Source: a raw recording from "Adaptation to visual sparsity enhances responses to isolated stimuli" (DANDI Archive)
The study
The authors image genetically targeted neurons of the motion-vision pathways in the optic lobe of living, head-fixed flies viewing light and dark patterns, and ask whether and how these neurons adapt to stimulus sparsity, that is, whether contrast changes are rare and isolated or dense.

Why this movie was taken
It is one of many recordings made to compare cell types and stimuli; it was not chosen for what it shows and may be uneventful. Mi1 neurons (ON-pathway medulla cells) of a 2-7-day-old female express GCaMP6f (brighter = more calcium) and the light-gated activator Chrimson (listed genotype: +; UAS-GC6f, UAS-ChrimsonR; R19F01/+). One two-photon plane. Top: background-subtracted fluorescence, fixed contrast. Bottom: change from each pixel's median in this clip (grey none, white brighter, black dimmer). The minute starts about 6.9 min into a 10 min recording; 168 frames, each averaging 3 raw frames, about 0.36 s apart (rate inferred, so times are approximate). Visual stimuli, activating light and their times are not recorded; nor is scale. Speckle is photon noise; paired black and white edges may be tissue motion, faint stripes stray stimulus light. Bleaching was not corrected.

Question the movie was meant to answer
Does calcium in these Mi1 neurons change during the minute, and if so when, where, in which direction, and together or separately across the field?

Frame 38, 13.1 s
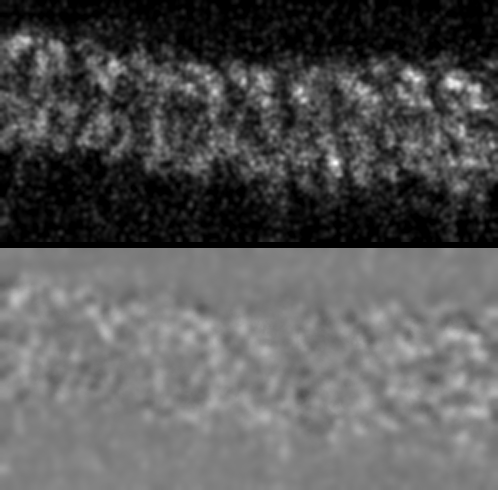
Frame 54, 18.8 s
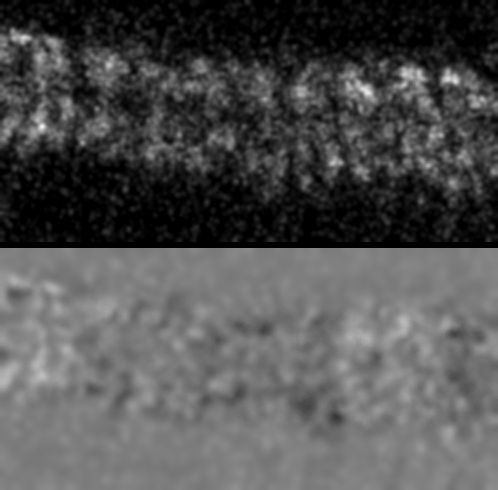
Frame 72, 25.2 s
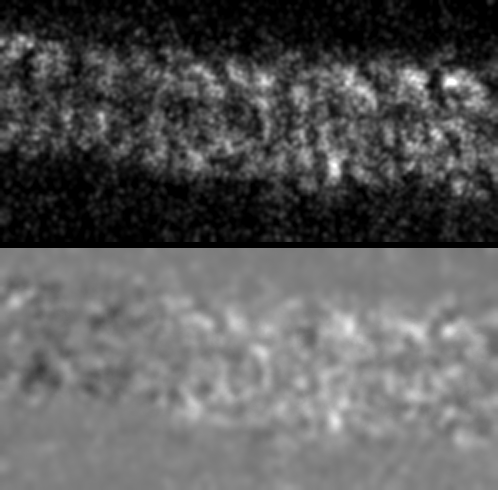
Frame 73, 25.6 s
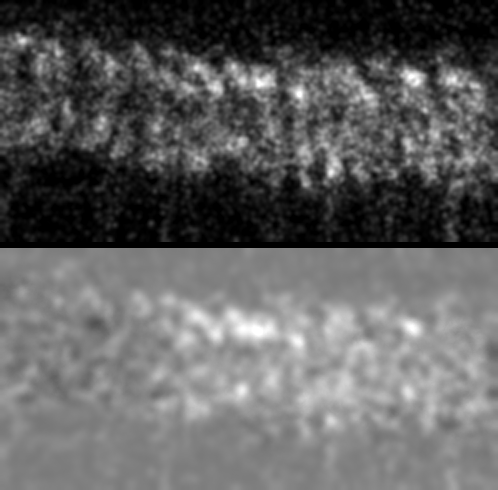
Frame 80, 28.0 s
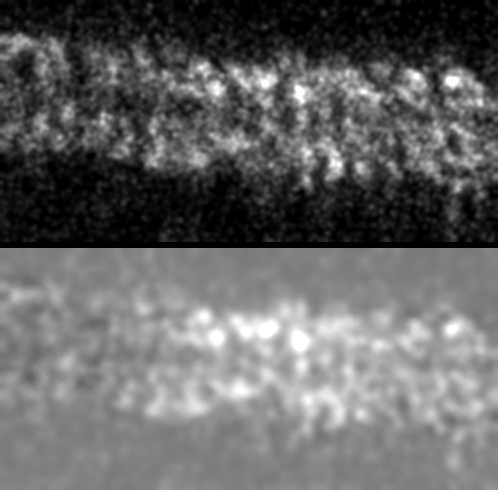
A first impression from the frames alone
Calcium transitions about 14.9 s apart predict an earlier switch near 10 s, where the row dips and then rises weakly. Seen: the row steps up at about 25.2 s, down at about 40.1 s and up again from 55.0 s, with background gradients noted at 40.1 and 55.0 s. Inference: stepping back one interval gives about 10.3 s. The background looks slightly different at 9.9 s, and the row dips about 10% at 10.6-11.0 s before its weak rise. The clip may therefore hold at least four stimulus epochs with graded outcomes: near rest, weak, strong, below rest, strong. Strict high/low alternation does not fit, because the 0-10 s stretch is not raised. The quiet first part could then hold a weakly driving stimulus rather than none. A comparison fly listed without Chrimson changes at nearly the same three later times, which favours a visual schedule.

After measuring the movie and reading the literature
Stray light reveals hidden 15-second stimulus switches
In one fly's recording, four brief stripes of light in the tissue-free background, about 15 seconds apart, mark probable stimulus changes, including one at 9.9 seconds before the three that shifted calcium strongly, but it is untested whether that earlier change caused the small dip and weak rise that follow it.

Mi1 neurons are columnar cells of the fly's ON pathway, so their calcium should follow what the fly is shown. Stimulus times were not saved. The first reader saw calcium steps about 15 s apart and guessed an unseen switch near 10 s. The decisive tests, a stimulus log and unsubtracted background over 10 min, cannot be run here. What remains supports a switch at 9.9 s, but not the graded outcomes built on it.

The row rises at 25.2 s, falls at 40-41 s and rises again at about 55 s. Near 10 s it dips in 21 of 24 column bins, then rises in all 24 from 12.4 s. Dips as deep occur in 3 of 105 other windows, so calcium alone does not establish a switch. Mean background shows none either, but it was subtracted frame by frame.

Subtraction cannot hide light that changes part-way through a raster scan, because only part of the image is then lit. Sharp row-aligned edges appear at 9.9, 24.9, 40.1 and 55.0 s (frames 29, 71, 114, 156): four of the five strongest background outliers, spaced 42, 43 and 42 frames. The later three predict frame 28.5, and frame 29 ranks first of the first sixty. A comb search selects the same four, p 0.003, though its grid was refined after they were seen. The left and right halves of the image show the edges independently; frame 71 is the weakest. Averaging three raw frames would dilute such edges, not create them. The fifth strong edge, at 56.1 s, is off the comb, so edges may also mark changes within an epoch.

Other movies help only partly. A fly listed without Chrimson, over the same frame numbers, steps at the same three later times, and its pulses end near 10 s; its edges appear near three of four times. A second recording has three edges 42-43 frames apart, but its phase match is weak evidence. No other movie, 0 of 5, gives a significant comb alone. A visual schedule is the likeliest cause; that the edges are display light is inference.

The graded series fails as a ranking. In the main fly the 'weak' epoch equals the one before (29.4 against 29.2 units); in the other fly the first epoch drives clearly, the second is quiet and the last is modest. The rise at 12.4 s has no edge and no counterpart there.

Biologically this is ordinary: Mi1 holds a plateau during light (PMC13211874), and stray stimulus light is a recognised nuisance (PMC7515906). The source paper was not reachable. What is left is practical: stray-light edges may help recover missing stimulus times in this file.

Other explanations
1) No switch near 10 s, only spontaneous fluctuation. For: dips this deep occur in 3 of 105 other windows. Against: the frame 29 edge and the other fly's pulses ending then. 0.06. For the dip alone it stays about even; for the 12.4 s rise about 0.6, since no edge accompanies it and 0 of 1 other fly shows it.
2) A luminance change inside a longer epoch rather than an epoch switch at 9.9 s. For: frame 159 and rec_16123750 show such edges. Against: exact 42-frame spacing. 0.06.
3) Chrimson activating-light schedule. For: this fly carries Chrimson, light times unlogged. Against: a fly listed without Chrimson steps at the same 3 times; but activating light seen by the eye is not excluded. 0.12.
4) Detector or alignment glitch. For: single averaged frames. Against: the comb, and calcium steps at three of the edges. 0.03.
5) Calcium fluorescence leaking into the dim mask: explains slow mean-background change in rec_16123844 and may inflate frames 159-167 here, but not sharp full-width edges in frame 29.

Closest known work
PMC13211874 (opened, passages) is nearest: Mi1 GCaMP6f two-photon responses to full-field flashes (5 s ON, 5 s OFF), a transient at light onset falling to a sustained plateau. Same: Mi1 calcium locked to stimulus epochs and sustained during drive. Differs: stimulus known, no Chrimson.
PMC7515906 (opened, passages): stimulus light within the detection range makes an artefact in two-photon images; fly-back delivery is the usual workaround. Same: stray stimulus light. Differs: a nuisance there, not a time stamp.
PMC8371135 (not opened; title and abstract): OFF-pathway contrast opponency, a different circuit.
Left as new: only the recovered switch time in this file.

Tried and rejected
Mean of dim pixels: no 10 s step. Linear background gradients: outliers at 40.1, 55.0 and 56.1 s, not 9.9 s. First comb search failed through coarse rounding (min z 0.3, p 0.99) and was replaced by a finer grid after the four frames had been seen, so its p value is not blind. Significant comb in other movies: 0 of 5. Shared clock phase with rec_16123749: weak, chance match 27%. Shared 2 s pulsing of the two flies at 0-10 s: modest 0.5 Hz peak (relative power 4.25), zero-lag correlation only 0.16; not claimed. Background mark for the 12.4 s rise: none.

